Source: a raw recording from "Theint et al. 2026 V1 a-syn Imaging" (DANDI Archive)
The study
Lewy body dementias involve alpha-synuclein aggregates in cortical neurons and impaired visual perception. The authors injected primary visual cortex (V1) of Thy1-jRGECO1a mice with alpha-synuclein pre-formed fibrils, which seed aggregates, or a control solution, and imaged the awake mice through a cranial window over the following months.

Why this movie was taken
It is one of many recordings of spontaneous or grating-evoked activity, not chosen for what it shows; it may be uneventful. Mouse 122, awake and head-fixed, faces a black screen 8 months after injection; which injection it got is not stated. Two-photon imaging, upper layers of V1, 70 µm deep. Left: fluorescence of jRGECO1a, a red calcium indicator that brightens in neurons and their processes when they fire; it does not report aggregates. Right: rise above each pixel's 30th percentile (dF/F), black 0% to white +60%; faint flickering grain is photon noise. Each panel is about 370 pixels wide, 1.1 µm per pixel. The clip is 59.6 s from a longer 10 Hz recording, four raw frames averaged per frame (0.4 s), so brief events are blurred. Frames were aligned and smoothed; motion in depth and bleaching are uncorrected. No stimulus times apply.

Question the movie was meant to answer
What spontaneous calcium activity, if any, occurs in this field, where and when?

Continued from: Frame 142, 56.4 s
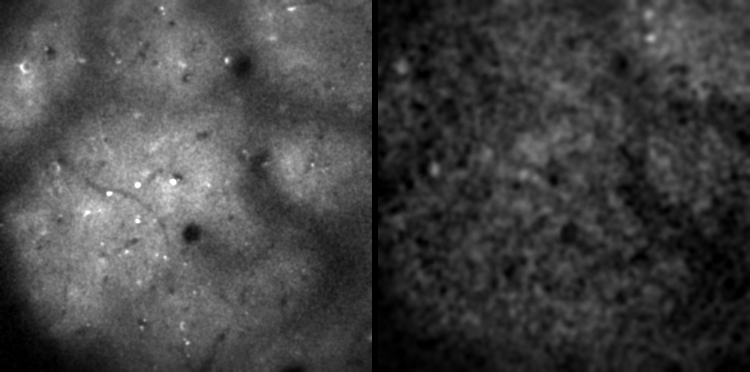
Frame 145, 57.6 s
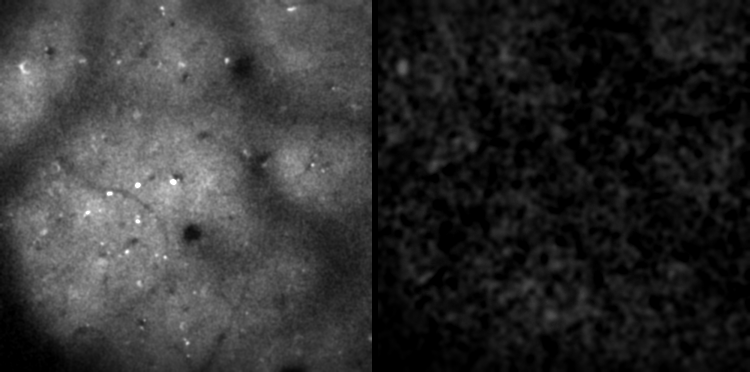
The neuropil's shared rise decays in steps over more than a second, from the 12-13% of the last frame to 9% at 56.8 s, 7% at 57.2 s and 4% at 57.6 s. This is among the most gradual declines of the minute. Since jRGECO1a in these mice would clear faster if firing stopped at once, input to axons and tufts probably tapers. The upper right corner falls soonest, from about 19% to 7% by 56.8 s with the loss of its two spots. That is quick but not too quick for the indicator; a regional volley or a small shift of the plane could each explain it.

The upper-left process gives one of its cleaner rises. It stands about 22-24% above its surroundings at 56.8 and 57.2 s, close to 40% in total, and drops to about 14% at 57.6 s. Its hook stays recognisable throughout, and it gains on the surrounding tissue while that tissue is already declining. A local calcium transient in a dendrite or axon is therefore likely here, although a change of focus cannot be fully excluded.

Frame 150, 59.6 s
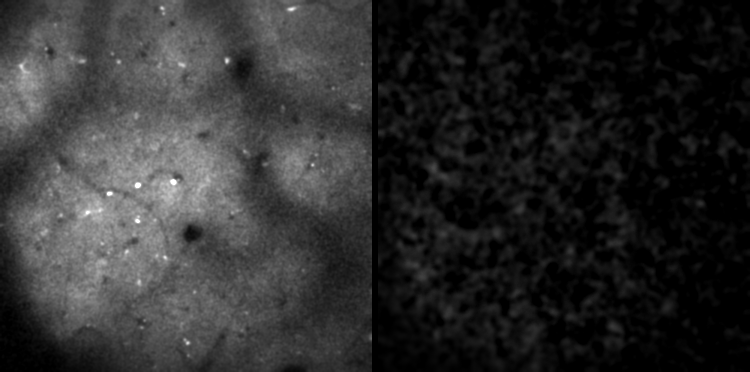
The neuropil ends the recording on a weak note. An even rise of about 5-6% at 58.0-58.4 s, probably modest shared input to axons and tufts, gives way to about -3% at 58.8-59.2 s before a faint, left-weighted level returns at 59.6 s. The capillary and puncta persist, so the drop most simply means that the shared input paused. The spot above the capillary strengthens in place from 57.6 s to about 17% above its surroundings at 58.4 s, then falls to 5% and 2%. That rise and fade would fit calcium in a bouton or dendrite, although this structure has also varied slowly with focus.

Over the minute, the clearest spontaneous activity is in the neuropil: repeated shared rises of about 5-13%, each lasting from one frame to a few seconds, with falls to as low as -13% between them. Distant corners of the field rise and fall together while inert puncta stay constant, which favours neuronal calcium over movement or illumination. Local transients in single small structures are sparser. Small depth shifts complicate several moments. None of this can be linked to alpha-synuclein.

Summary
In superficial V1, probably layer 1, apical tufts and axons form a dense neuropil. Firing or synaptic input lets calcium into these processes and jRGECO1a brightens. In Thy1-jRGECO1a mice its signal halves in about 0.11-0.18 s, measured in anaesthetised V1 cell bodies [PMC6181368], so a brief volley can appear and vanish within one or two of these 0.4 s frames.

The neuropil was not silent. It rose and fell as a population throughout, with peaks of about 10-13% at 8.0, 15.2, 18.8-20.4, 23.2, 35.6, 45.6, 49.2, 53.6 and 56.4 s. Lows lay between them, the deepest at 25.6 s (-13%) and 28.0 s (-11%). Some rises were one frame long; others held for over a second or declined in steps (18.8-20.4, 35.6-36.8, 56.4-57.6 s). Opposite corners of the field, almost 400 µm apart, moved together, although left and right sometimes differed.

A few small structures brightened on their own: one at the lower right edge (12.0-12.8 s), a ring in the upper centre (14.0-14.4 s), one near the upper right edge (20.0-21.2 s), a pair about 240 µm apart (55.2-56.0 s), and the upper-left process repeatedly. No structure could be identified as a cell body with confidence.

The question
The movie largely answers the question. Spontaneous activity occurs, chiefly as weak shared calcium rises across the whole neuropil every few seconds, plus sparse local transients. Three things favour calcium for the shared part. The largest swings at 25.6 and 27.2-27.6 s come with almost no change in anatomy. Small inert puncta keep their own brightness while the haze around them varies by over 20%, which excludes changes in illumination. And coherent fluctuation is known for V1 neuropil, over at least 200 µm [PMC5519560].

The best local evidence is the pair at 55.2 s, which rose together and faded in parallel over about a second, and the upper-left process at 56.8-57.6 s. Small depth shifts did occur, most clearly near 15.2, 18.8, 34.4 and 56.4 s, so spots that appear only then are doubtful, and some slow changes, such as the spot above the capillary, may be drift. Behaviour was not recorded, so the driver of the shared rises is unknown. The movie reveals no effect of alpha-synuclein, since the injection is unknown and there is no comparison.

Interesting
1. The brightest puncta near the capillary are saturated in this display, so nothing can be said about their activity. Dimmer puncta do not follow the neuropil, as expected of indicator in lysosomes, known for jRGECO1a [PMC4846379], or of lipofuscin. I am confident that most are inert, less so of their identity. Matched LAMP1 staining and spectral imaging would test this; staining for phosphorylated alpha-synuclein could check for overlap with aggregates.

2. The shared rises are sometimes uneven: right-weighted at 27.2 and 52.8 s, left-weighted at 45.6 and 53.2 s. Different axon populations could reach different parts of the field, or the brain could tilt slightly. My confidence in the regional reading is moderate at best. An activity-independent label imaged simultaneously, with pupil and running records, would separate these.

3. Several active structures look like rings or hooks about 10-15 µm across: the upper-left process, the upper-centre sites at 14.4 and 55.2 s, and the upper-right one at 18.8 s. They could be small cell bodies with indicator-free nuclei, dendrites looping round a capillary, or swollen neurites. My confidence in any one of these is low. Tracing each through a z-stack would identify it.

